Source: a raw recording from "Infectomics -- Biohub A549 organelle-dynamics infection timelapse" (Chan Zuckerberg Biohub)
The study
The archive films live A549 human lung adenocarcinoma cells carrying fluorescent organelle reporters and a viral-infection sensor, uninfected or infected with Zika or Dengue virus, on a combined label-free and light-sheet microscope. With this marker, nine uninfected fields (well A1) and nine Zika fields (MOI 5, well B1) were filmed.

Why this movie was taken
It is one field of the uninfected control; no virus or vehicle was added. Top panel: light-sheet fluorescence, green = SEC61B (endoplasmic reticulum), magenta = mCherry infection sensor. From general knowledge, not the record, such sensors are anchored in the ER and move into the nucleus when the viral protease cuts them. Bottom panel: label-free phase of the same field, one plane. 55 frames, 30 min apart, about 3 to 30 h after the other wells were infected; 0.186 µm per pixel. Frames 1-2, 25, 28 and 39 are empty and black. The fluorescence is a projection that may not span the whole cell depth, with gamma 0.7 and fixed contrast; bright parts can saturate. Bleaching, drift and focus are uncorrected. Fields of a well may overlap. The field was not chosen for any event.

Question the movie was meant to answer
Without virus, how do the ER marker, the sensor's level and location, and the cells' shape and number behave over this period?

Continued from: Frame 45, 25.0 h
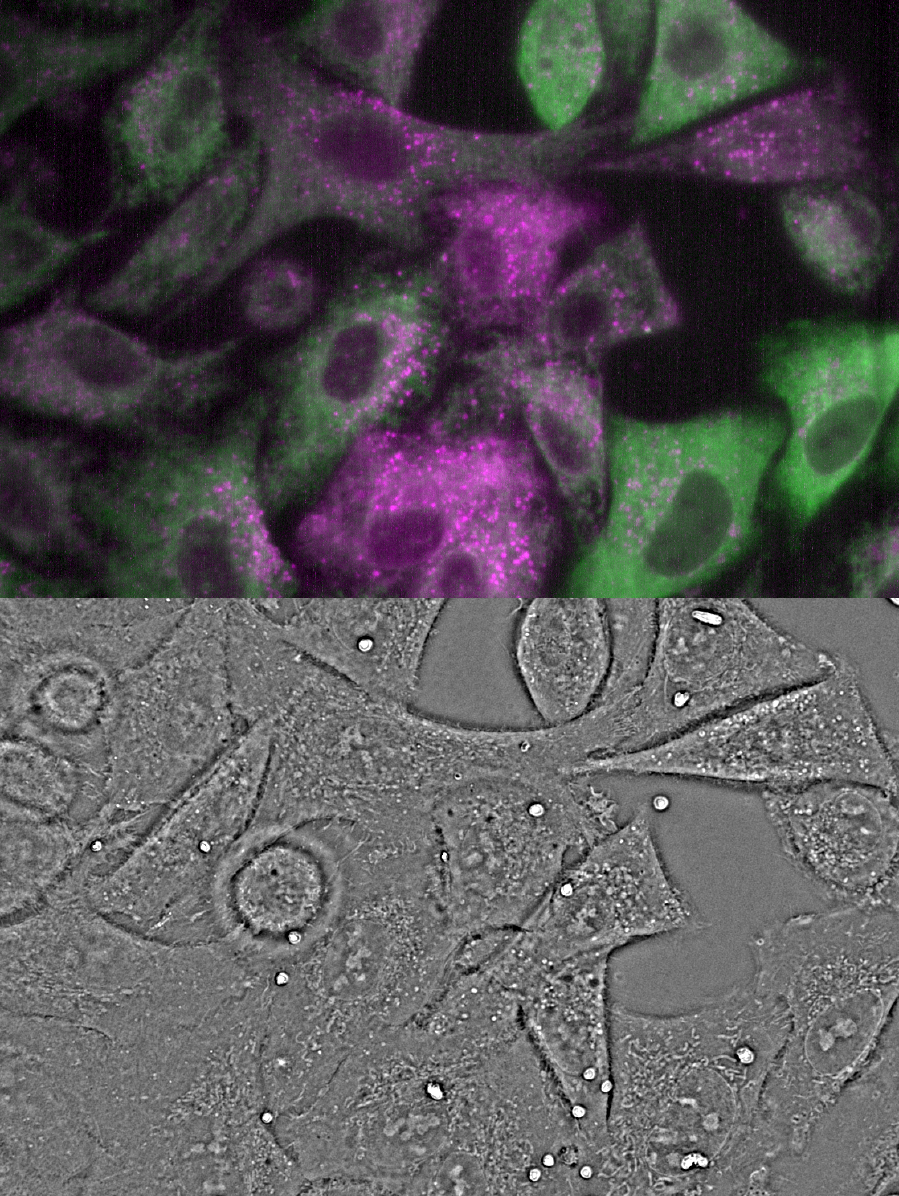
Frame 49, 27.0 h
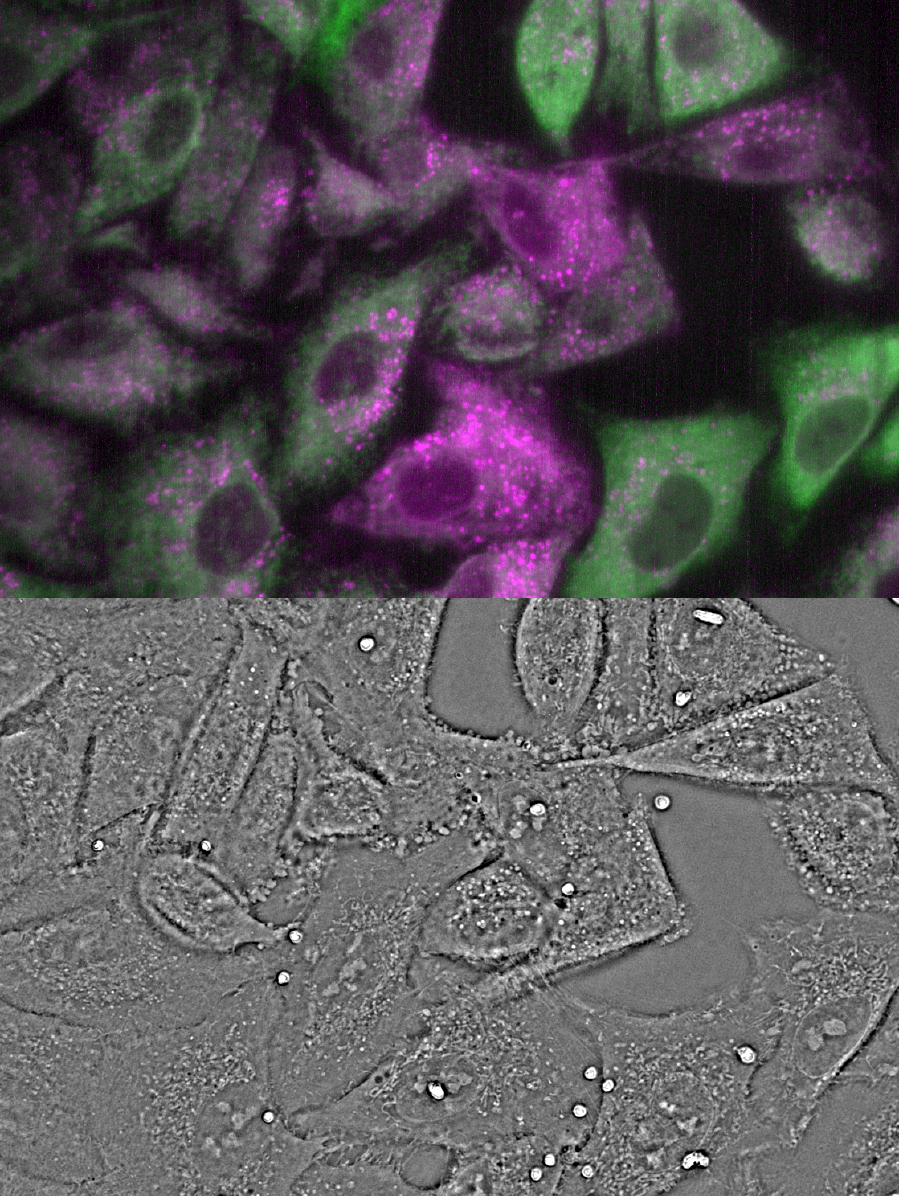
The triangular cell completes mitosis, and its neighbourhood rearranges. By 25.5 h two small spheres replace the single one. The upper flattens from 26.0 h, while the lower stays rounded until 26.5 h and is elongated by 27.0 h, so respreading is unsynchronised, perhaps because crowding limits adhesion. At the left edge, the two rounded bodies have already flattened by 25.5 h, supporting division there.

The broad upper cell most likely divides next. At 25.5 h its large nucleus is still clear; by 26.0 h it has abandoned its wide lamella and contracted, its nuclear outline is gone, and SEC61B and puncta surround a small, irregular dark interior, as expected once chromosomes and spindle exclude ER. At 26.5 h a gap separates smaller cells in its place, and by 27.0 h two puncta-bearing cells lie on either side of the upper daughter, one with a nucleus again visible. The furrow itself was not caught.

The small indented cell withdraws its lower tail and becomes a granular oval. Its probable birth near 20.5 h makes another mitosis unlikely, favouring actomyosin contraction. Beaded, bleb-like edges on the bright oval cell at the top largely subside by 27.0 h without death.

Sensor mCherry remains punctate, with nuclei still darker than cytoplasm in the mCherry-rich cells.

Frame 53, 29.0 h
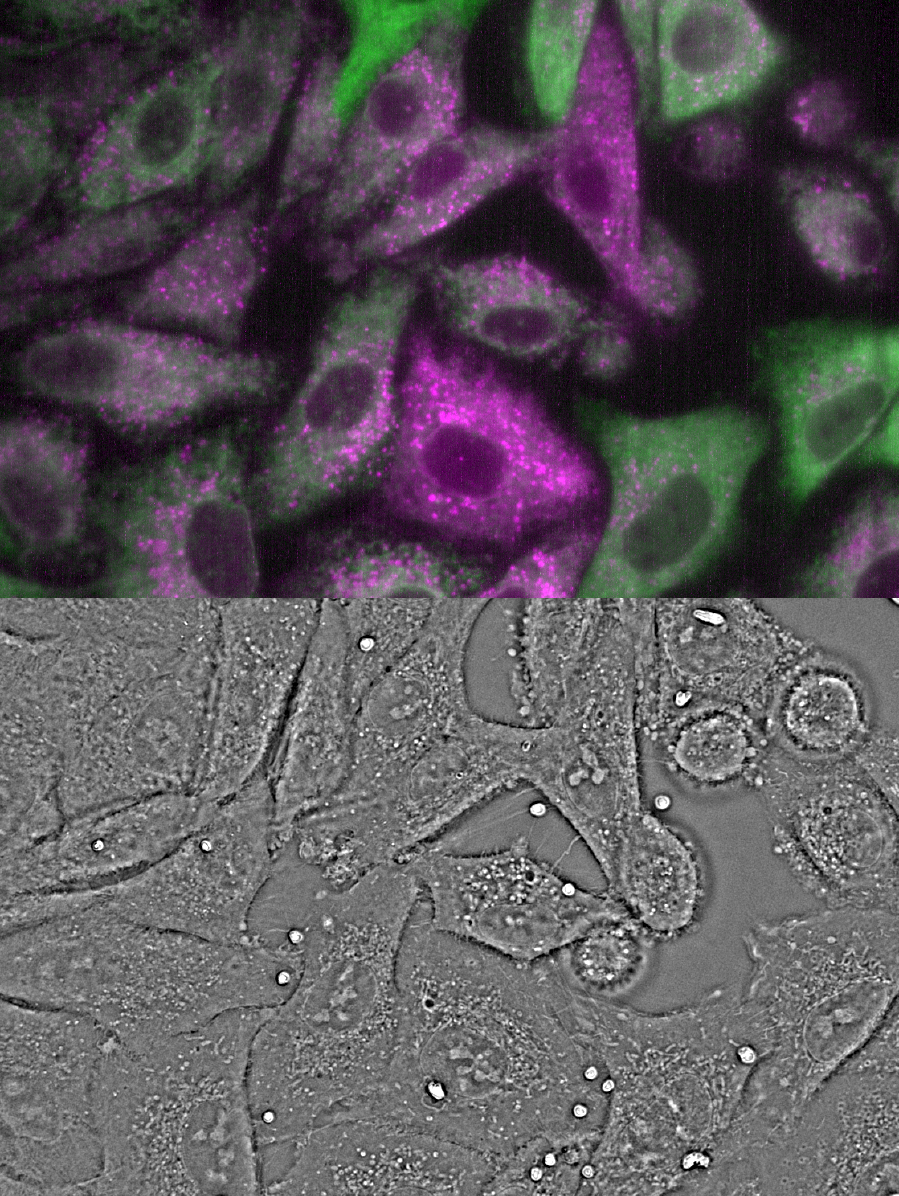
Two neighbouring cells divide within about an hour of each other, so the control layer is still proliferating late in the movie. The puncta-bearing polygon under the upper mCherry-rich cell rounds by 27.5 h, is a furrowed dumbbell at 28.0 h and is two cells by 28.5 h. One daughter is already flattening against its neighbour at 29.0 h, while the other stays a small sphere, again showing unsynchronised respreading. The spindle-shaped cell at upper right keeps its long tail until 28.0 h while its body rounds, then is two-lobed at 28.5 h and two separate spheres at 29.0 h.

The upper mCherry-rich cell elongates between the SEC61B-rich cells, opening a gap crossed by probable retraction fibres. The granular oval respreads with a lacy SEC61B fringe and a clear nucleus, supporting reversible contraction rather than mitosis.

Sensor mCherry stays punctate, and interphase nuclei remain darker than mCherry-rich cytoplasm. The new spheres show no resolvable nuclei, so sensor location cannot be judged there.

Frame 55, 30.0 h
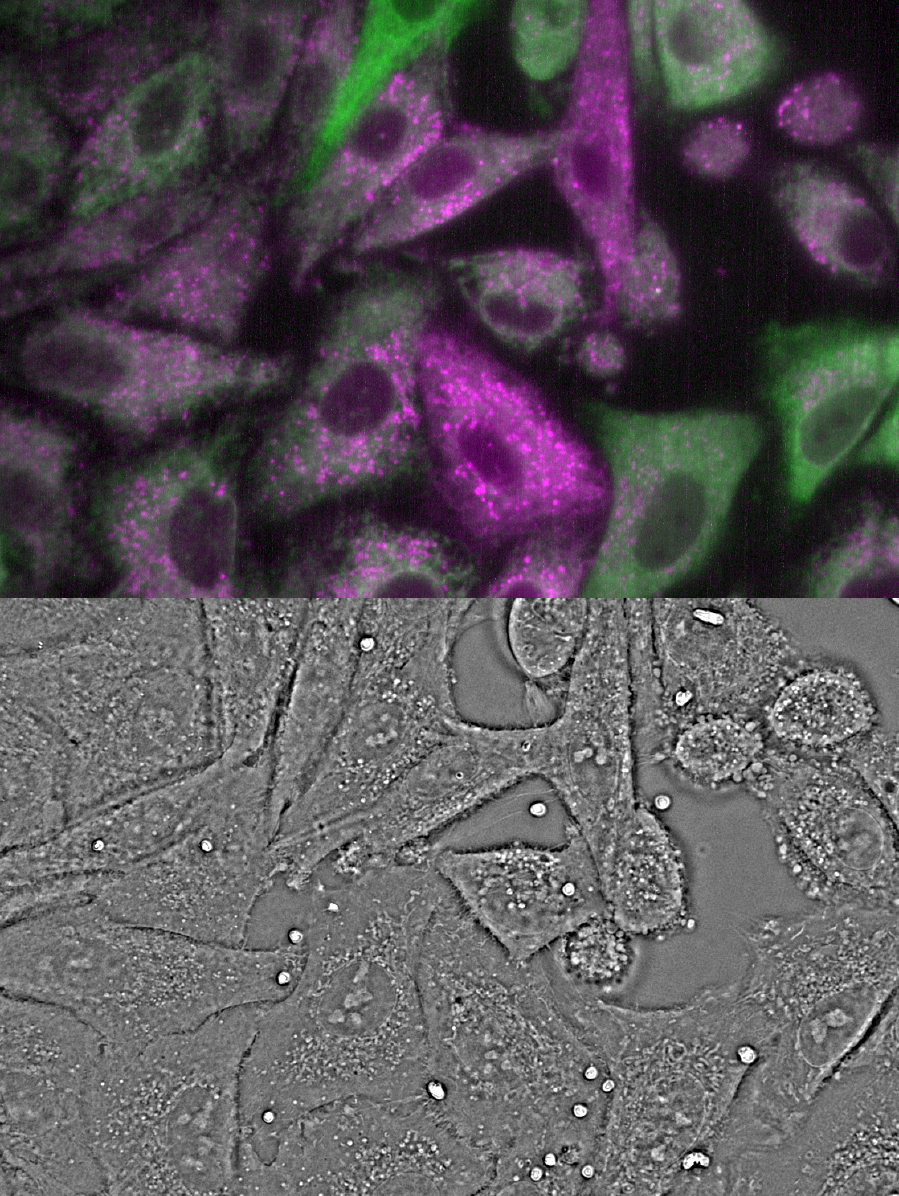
The control layer ends the movie still dividing and moving. The two upper-right daughters stay rounded at 30.0 h, but their smooth outlines have become broader and granular in phase, so they are probably starting to reattach. Of the other pair, one daughter remains a small sphere an hour and a half after separation.

The brightest SEC61B cell drives a tapered process down between its neighbours, and its nucleus begins to enter view. The oval SEC61B-rich cell beside it shortens after 29.5 h, leaving a fan of retraction fibres; this could be mitotic rounding or plain contraction. The lower mCherry-rich cell narrows as its left neighbour broadens. The formerly granular oval loses its right-hand extension and its nucleus is indented again, so its respreading was partial.

Across the usable frames, uninfected cells repeatedly divide, with no clear death, while sensor mCherry stays mainly punctate without convincing nuclear release. Shape change, rounding and nuclear indentation alone therefore cannot indicate infection.

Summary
Uninfected A549 cells kept their ER organised while crawling, exchanging contacts and dividing. SEC61B filled the cytoplasm and outlined interphase nuclei throughout, reaching cell margins more or less clearly as focus changed. From 4 to 10 h the cells mainly tested protrusions and contacts; common shifts of all nuclei by 3-5 µm were field drift. The first clear division came at 10.5-11.0 h (vacuolated cell); others followed at 15.5-16.0, 17.5-19.0 (two), 20.0-20.5, 24.5-25.5 (two), probably 26.0-26.5 (the large left-hand, later broad upper, cell), and two more at 28.0-29.0 h, some inferred without a visible furrow. Several were cells followed since 4 h, including the central cell (later triangular, 25 h), the polygonal cell and the spindle-shaped cell. Rounding cells withdrew long extensions, often leaving retraction fibres, and SEC61B surrounded a dark interior in the clearest spheres. Daughters that respread usually regained SEC61B-outlined nuclei within one to two hours, consistent with envelope re-formation by ER membranes. Between divisions, cells migrated into gaps (central cell, more than 20 µm from 14 to 17 h; mCherry-rich cells, 12.5-24 h), probably by actin-driven protrusion and actomyosin retraction. Division and immigration crowded the layer with smaller cells. No clear death was seen.

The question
The movie answers this largely. Shape and number are clear: cells spread, narrow and round reversibly, and about a dozen cells with nuclei well in view at 4.0 h become more than twenty by 30.0 h, with entry and exit contributing. SEC61B keeps its perinuclear, rim-outlining pattern, but the persistent bright lower-right cell loses at least half its signal between 4.0 and 30.0 h (it saturates at the start); bleaching, thinning as it spreads, focus or lower expression could explain that. Sensor mCherry stays mainly in cytoplasmic puncta. Its strong late signal comes partly from bright cells entering the field. In sampled interphase cells nuclear mCherry stays around half the cytoplasmic level (ratios about 0.3-0.8, from 4 to 30 h). The same measure in one Zika field (MOI 5) passes 1 by 14.5 h and reaches about 2 by 20.5 h, so release of that size would have been seen here; low-level leakage cannot be excluded. One other control field also stays near 0.6. Hand-picked nuclei in few fields, haze and uncorrected intensity prevent firm level measurements.

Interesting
1. The sensor accumulates in puncta rather than an SEC61B-like network (4.0-30.0 h), and puncta also occur in another control field. A related ER-anchored flavivirus sensor stays at the ER without active protease (PMC12336820). This could mean turnover in lysosomes, where mCherry keeps its fluorescence (PMC3931630), or aggregation. The pattern is certain, its identity is not. Test with LAMP1 or LysoTracker, lysosomal protease inhibition, and an uncleavable sensor.

2. Sister cells often respread at different speeds: one daughter of the 28.0 h division broadens by 29.0 h, while its sister is still a small, increasingly granular sphere at 30.0 h; the pair born at 25.5 h also differed. Crowding, unequal inherited adhesions or a damaged sister could explain this. The delay is clear, the cause is a guess. Test by tracking many pairs at low and high density with an adhesion marker and a death marker.

3. One nucleus developed a deep cleft (17.0-19.0 h), gathered puncta into it, then divided; a daughter's nucleus was smooth by 22.5 h. In other human cells dynein anchors centrosomes to the nuclear envelope in late G2 and prophase (PMC6400558), so this may be a centrosome-associated indentation before mitosis, or compression. Confidence is low from one cell. Test with centrosome, tubulin and lamin markers, imaged in three dimensions every few minutes.

